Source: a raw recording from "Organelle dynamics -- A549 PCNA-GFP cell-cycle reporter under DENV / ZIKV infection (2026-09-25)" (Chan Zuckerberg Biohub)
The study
Live A549 human lung adenocarcinoma cells, endogenously tagged with PCNA-GFP, were left uninfected (well C2) or infected at MOI 5 with dengue virus (C3) or Zika virus (C4), 33 fields per condition. They were seeded at 70,000 cells per well and imaged in 3D on the mantis correlative label-free and light-sheet microscope.

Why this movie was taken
It is one dengue field (well C3) from a collection made to follow cell and organelle dynamics during infection; it was not chosen for what it shows. Left panel: PCNA-GFP fluorescence (white), a reporter of DNA replication foci in S phase. Right panel: label-free phase of the same field, one plane. No channel reports which cells are infected. 91 frames, 30 min apart, 3 h to 48 h after infection; 0.227 µm per pixel. The fluorescence is a projection that may not span the cells' whole depth, shown with gamma 0.55 and fixed contrast; the brightest parts can saturate. Bleaching, drift and focus are uncorrected. Fields of one well can overlap, so they are not independent replicates.

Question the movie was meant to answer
Over 3 to 48 h after dengue virus was added, do the PCNA-GFP signal, cell-cycle behaviour and cell shape change, and if so when and in which cells?

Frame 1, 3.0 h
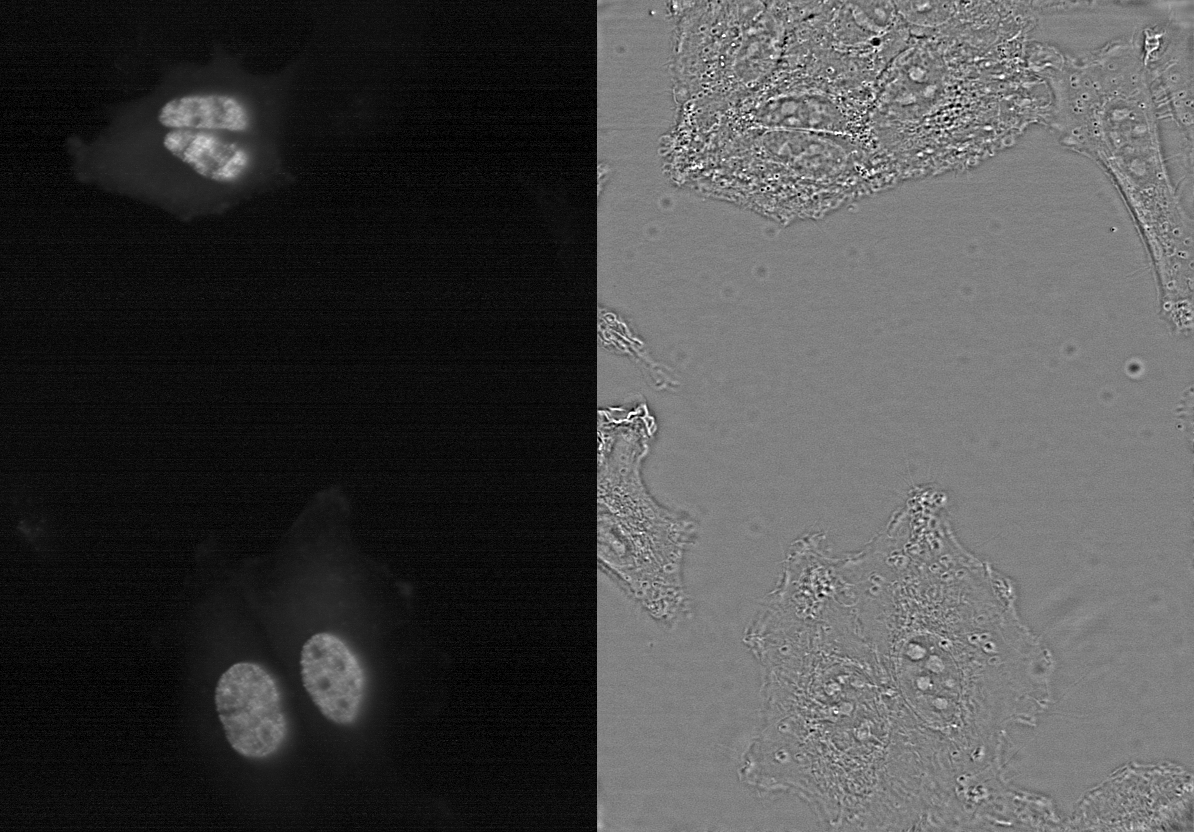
These A549 lung carcinoma cells carry PCNA, the ring-shaped clamp that holds polymerases on DNA, fused to GFP. In other cell lines, PCNA is diffuse in the G1 nucleus, gathers at many fine replication sites in early S phase and at fewer, coarser ones late in S, then spreads out again in G2. Dengue virus is an RNA virus that copies itself on remodelled ER membranes in the cytoplasm, so any effect on the nuclear cycle would come through stress, innate signalling or viral proteins acting on the host.

At 3 h, the cells are well spread and adherent, in small islands with open substrate between them. Four nuclei carry clear PCNA-GFP, while several neighbours seen in phase show little or none, so the reporter follows only part of this population. The lower pair has a finely granular signal broken by dark holes that match the nucleoli in phase, consistent with early S phase, though one time point cannot exclude G1 or G2 texture. The closely apposed upper pair is brighter, with broad patches and dark bands but no discrete foci, so their phase is unclear; they may be sisters. No cell is rounded for mitosis or visibly dying. Virus is probably still entering or beginning translation, and nothing here identifies infected cells.

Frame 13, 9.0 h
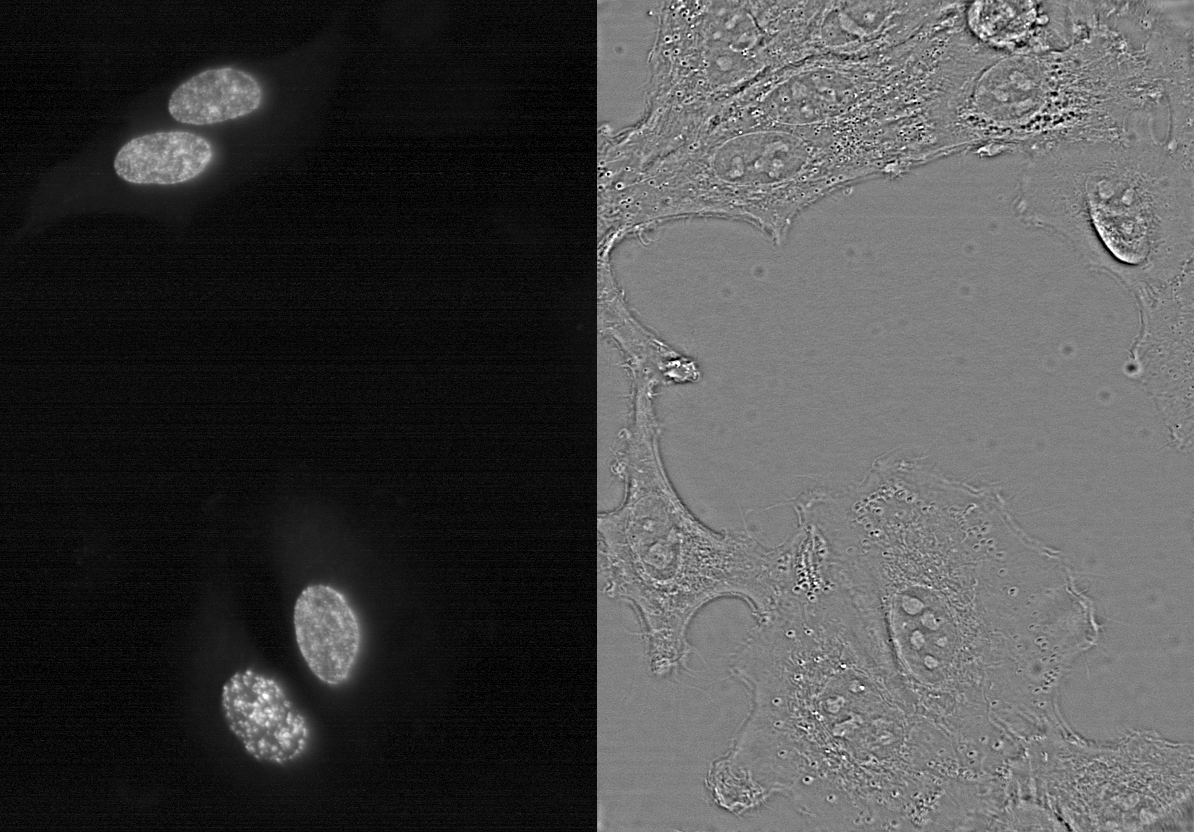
The lower pair is moving through S phase, but not in step. From 3 to 6 h the left nucleus stays finely granular; between 7 and 9 h its PCNA-GFP gathers into many coarse, bright foci. That is the expected shift from early to later S phase, as replication moves into larger domains, probably late-replicating heterochromatin. Its neighbour develops only fine puncta and a brighter rim by 8 to 9 h, so it probably lags, in mid S.

The upper pair changes from patchy, compressed nuclei to plumper, separate, finely textured ones by 6 h, with small puncta appearing by 8 to 9 h; they may be sister cells moving from G1 into early S.

The cells also crawl and spread, and the left-hand cell reaches the lower island. A rounded cell at the upper edge by 9 h could be mitotic or dying. Replication is evidently not blocked in the lower pair, though their infection status is unknown.

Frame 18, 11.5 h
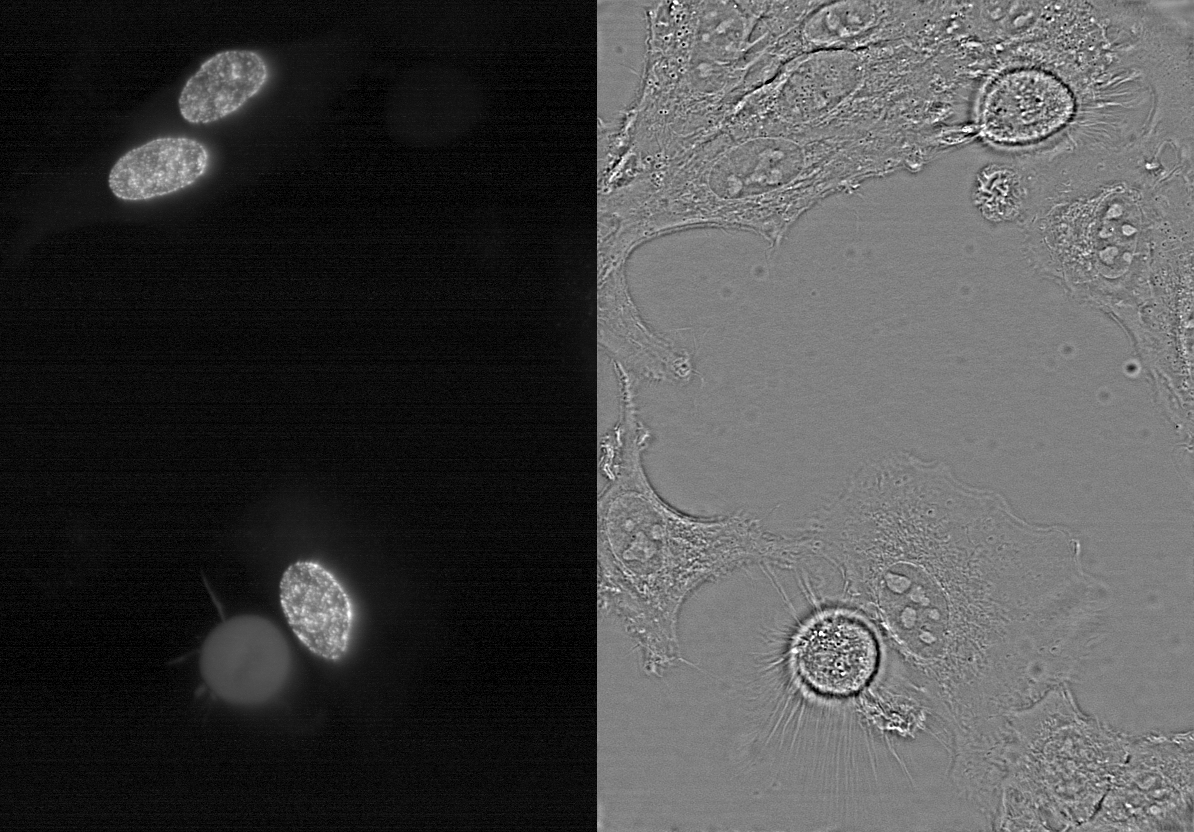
The lower-left cell finishes DNA replication and enters mitosis. Its coarse PCNA foci dwindle to a few, some beside nucleoli, by 9.5 h and are gone by 10 h, leaving diffuse PCNA excluded from nucleoli: the clamps have probably been unloaded as the last late-replicating domains finished. This G2-like state lasts about 1 to 1.5 h. By 11.5 h the cell has rounded on retraction fibres and PCNA fills it, dimmer, even entering some fibres, so the nuclear envelope has evidently broken down and the nuclear pool has diluted into the cytoplasm.

Its neighbour sharpens into brighter puncta with a peripheral rim, supporting mid S phase. The upper pair also becomes more punctate, so both are probably now replicating.

Barely labelled cells cycle too. One at the lower edge rounds on fibres at 10.5 h and is replaced by two spreading cells with a new border between them by 11.5 h, so it divided. The cell rounded at the upper edge at 9 h is flat again with blebbing margins by 9.5 h, which fits mitotic exit rather than death. Another, in the upper island, rounds at 11.5 h, probably for mitosis. Cycling thus continues 11.5 h after virus addition, though infection status remains unknown.

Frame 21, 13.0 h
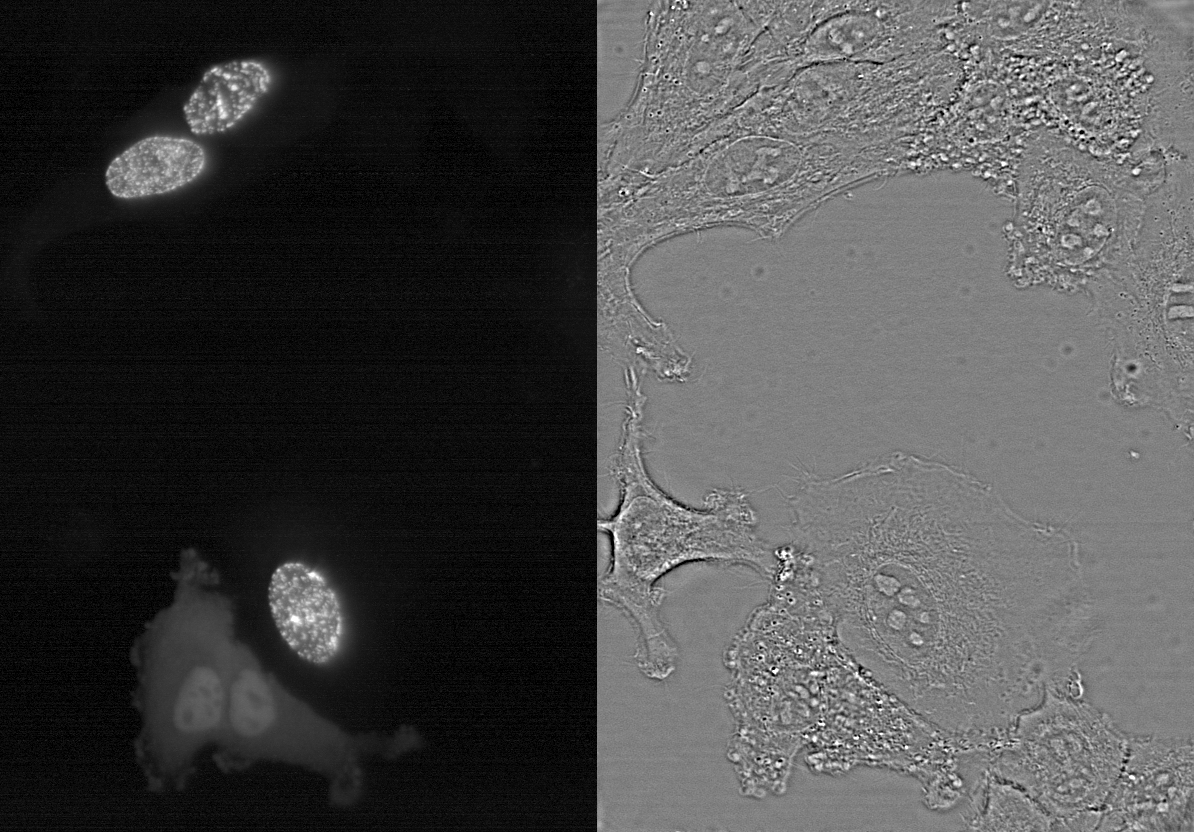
Both rounded cells complete mitosis, confirming that they had rounded to divide rather than die. The labelled cell goes from a single sphere to two blebbing daughters within 30 min. By 12.5 h they flatten and rebuild nuclei, in which PCNA is only modestly enriched over the cytoplasm and shows no replication foci. This fits early G1: new envelopes have formed and PCNA is probably still being re-imported, with dark, nucleolus-like gaps clearer by 13 h. The daughters, distinct at 12 h, then press together so closely that their border is not resolved; overlap is likely, but failed abscission cannot be excluded. The barely labelled upper cell likewise yields two spreading daughters.

The undivided lower neighbour's foci become brighter and coarser, suggesting mid to late S. The upper pair now diverges: one nucleus gathers PCNA into coarse clusters while the other stays finely punctate, so the first is probably further through S. At 13 h, division and replication continue in these cells, whose infection status is unknown.

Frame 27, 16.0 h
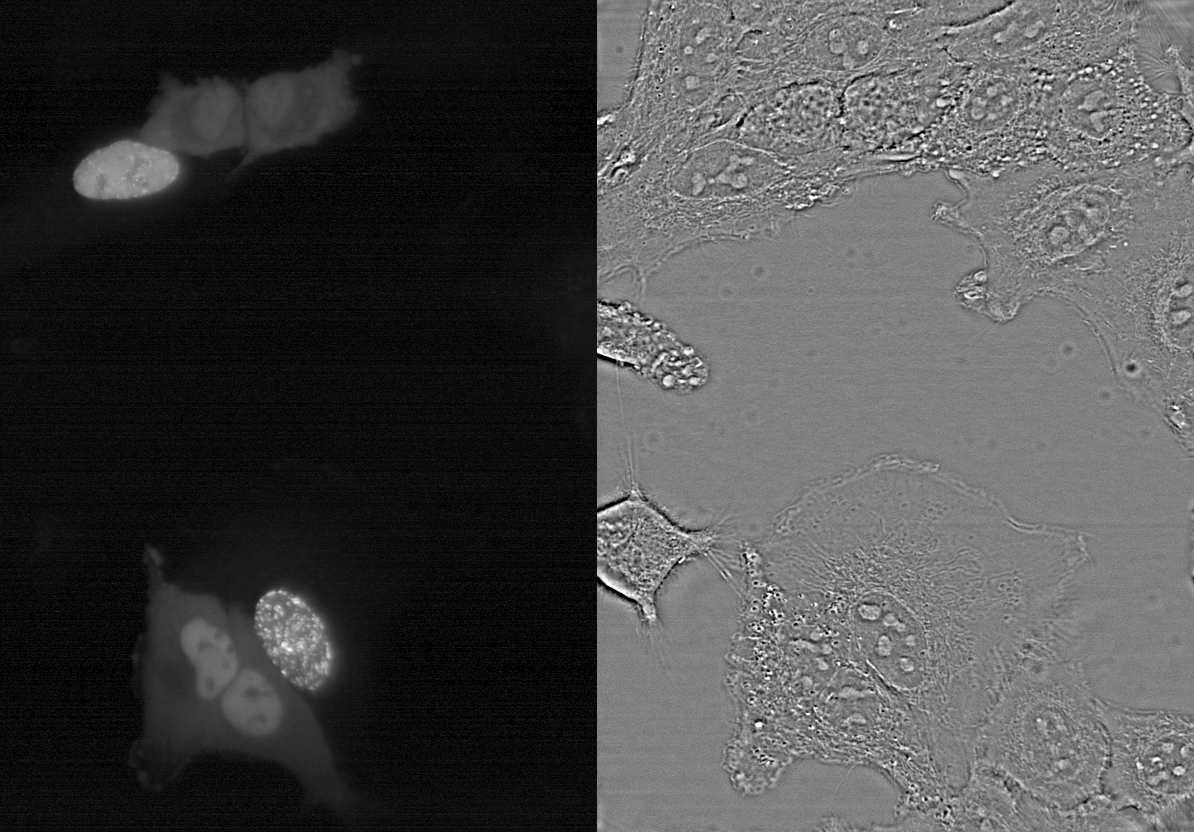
Another labelled cell, the upper one with coarse clusters, finishes S phase and divides. Its PCNA foci shrink to a few by 13.5 h and are gone at 14 h; the G2-like state lasts about 1 h. At 15 h PCNA floods the rounded cell, and by 15.5 h there are two daughters, which spread by 16 h. A barely labelled cell at the left edge between the islands rounds on fibres at 15 h, and a blebbing, spreading cell emerges there by 16 h, so it probably divided too.

The undivided lower cell is less orderly. Its bright foci nearly vanish between 13 and 13.5 h, leaving a few dim puncta beside nucleoli and at the rim while free PCNA evens out through a sharply outlined nucleus of unchanged size, about 285 µm²; they return abruptly at 16 h. Simple G2 entry does not fit; clamps probably came off DNA and reloaded as replication paused and resumed. A field-wide focus shift is unlikely, because the upper nucleus keeps crisp foci at 13.5 to 14.5 h. That nucleus coarsens by 14 h and smooths from 15 h but retains small puncta, so its G2 status is provisional.

The earlier lower daughters enlarge their nuclei without foci, consistent with G1; their separation remains unresolved.

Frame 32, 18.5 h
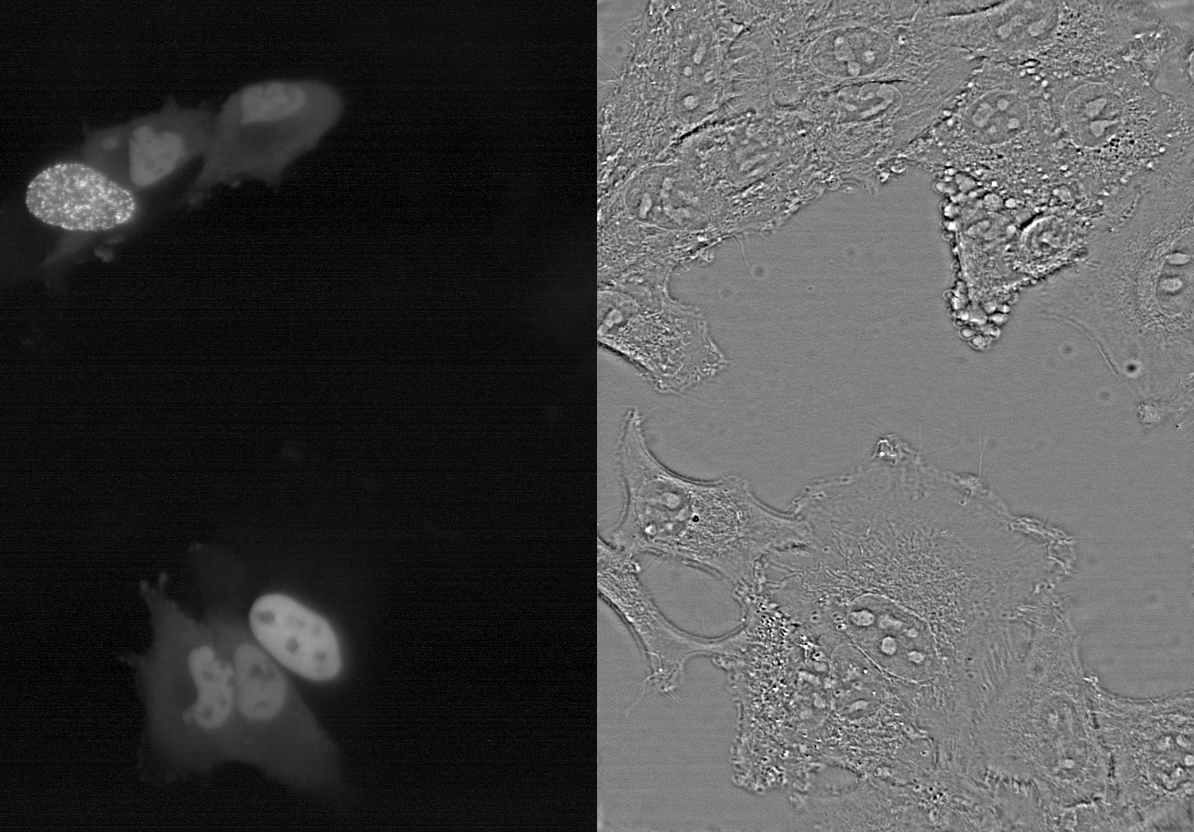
The upper undivided nucleus resumes assembling replication sites, so its smooth interval was not G2. PCNA stays nearly even, with faint puncta, from 16 to 18 h, then gathers into many bright foci by 18.5 h as the nucleoplasm between them dims, as expected if free clamps load onto DNA. The lower nucleus showed the same lull and abrupt return; it now loses its foci in order, fewer and coarser by 17.5 h and gone at 18 h, probably finishing S phase and entering G2. A real replication pause is likely in both: outlines and nucleoli stay sharp, and from 16 to 17.5 h one nucleus is smooth while the other is full of foci, so focus alone does not explain it. None of eleven S-phase nuclei followed in uninfected fields of this experiment did this, which makes infection stress a candidate cause but does not prove it.

Two barely labelled cells also divide: one at the left edge rounds at 16.5 h and gives two daughters by 17 h; another, below the upper island, rounds at 17.5 h and yields blebbing daughters by 18 h.

The upper labelled daughters re-concentrate PCNA in their nuclei without foci, fitting G1. One has an indented nucleus and a small separate PCNA body, probably a micronucleus from a missegregated chromosome. The lower daughters still show no resolved border.

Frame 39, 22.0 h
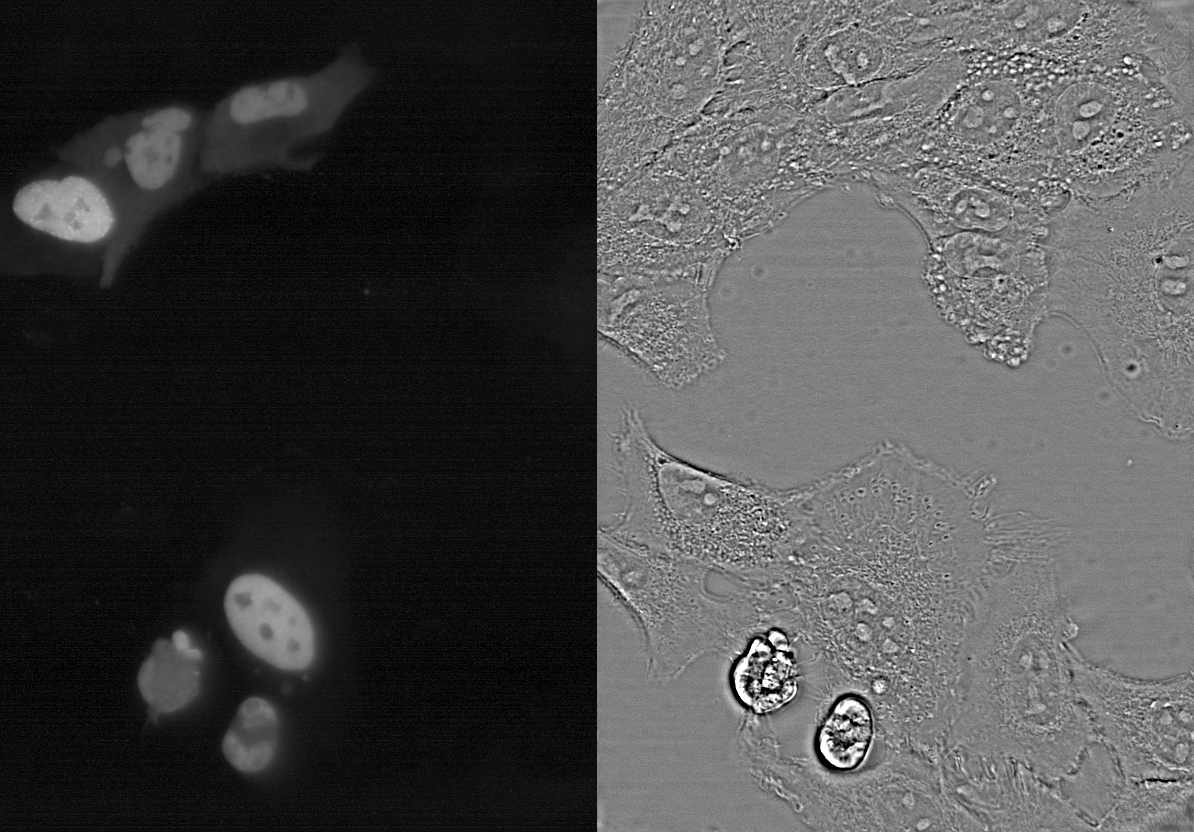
The two lower labelled daughters die one after the other, 7 to 9 h after the division that made them. The one beside the undivided nucleus retracts and blebs at 19.5 h, is a granular ball by 20 h, and by 21 h is a compact, phase-bright body with clumped PCNA. Its sister is still spread at 20.5 h, then shrinks and blebs by 21 h and rounds up with bright fragments by 22 h. The lack of daughters and the fragmentation fit apoptosis, not mitosis. Their separate collapses argue against my earlier possibility of failed abscission. Sisters often die close together in other lines because they inherit similar protein levels; dengue, a division fault or light damage could be the trigger.

The undivided lower neighbour keeps diffuse PCNA for about 4 h. Its presumed G2 outlasts the 1 to 1.5 h seen in the cell that divided at 11.5 h, but three uninfected nuclei of this experiment took about 2 to 4.5 h from last foci to mitosis, so it is not yet clearly delayed. In the upper undivided nucleus the burst of foci fades within 2 h to fine puncta, many at the rim, by 21 h; replication has slowed but not clearly ended.

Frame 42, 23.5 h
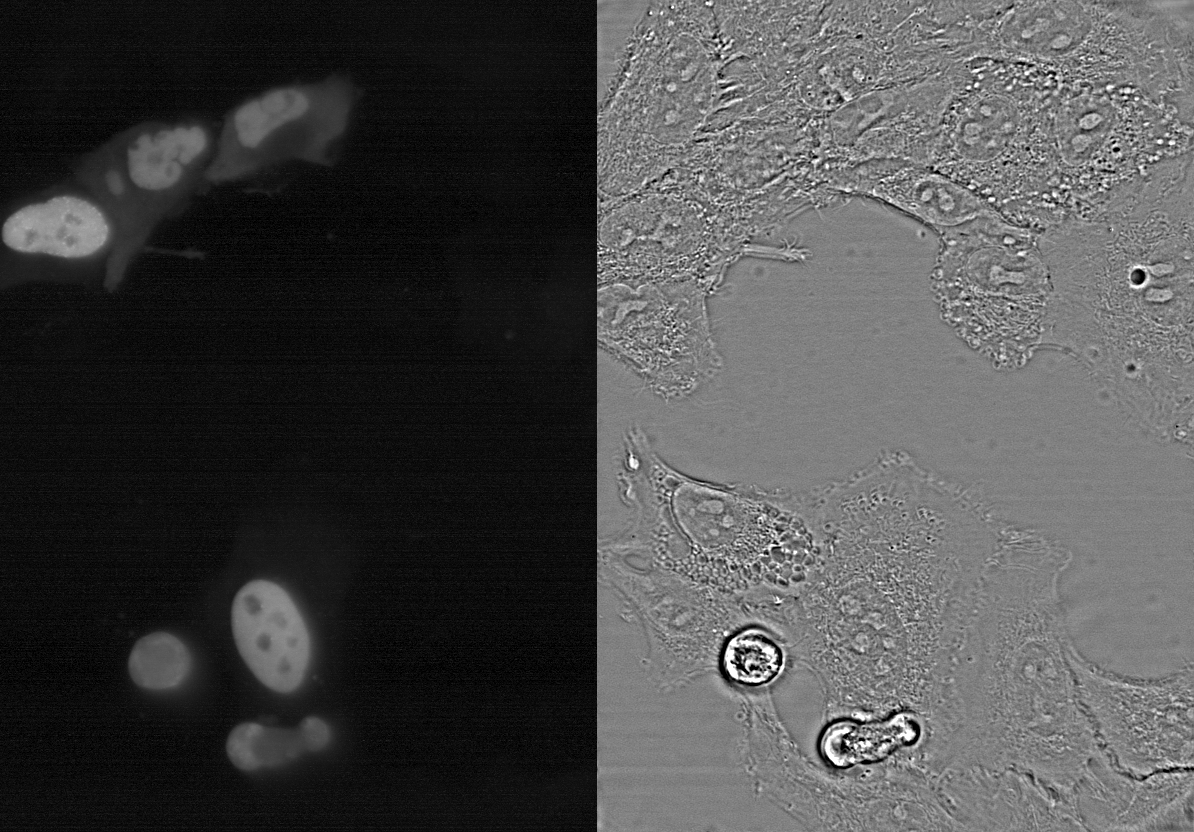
The cell at the left of the lower island, which has almost no PCNA-GFP, is vacuolating: its granular cytoplasm at 22 h gains a cluster of large vesicles beside the nucleus by 23 h. It remains attached. Swollen endosomes, lysosomes or ER could each look like this in phase. Dengue remodels ER and can cause vacuolation in other cells, but uptake of debris from its dying neighbours or general stress fits too, and some uninfected cells in this experiment also vacuolate.

The lower undivided nucleus keeps diffuse PCNA around clear nucleoli, now about 5.5 h after losing its foci and beyond the 2 to 4.5 h measured in uninfected nuclei, which begins to suggest a G2 delay or arrest. The upper undivided nucleus still carries small bright puncta, many near its rim, so it is probably still replicating slowly, perhaps in late S.

The upper daughters remain focus-free, consistent with G1 8 h after division; one nucleus grows more lobed and keeps its probable micronucleus, while the other curves around a PCNA-poor patch of cytoplasm. The two dying sisters stay detached and rounded or blebbed, without recovery.

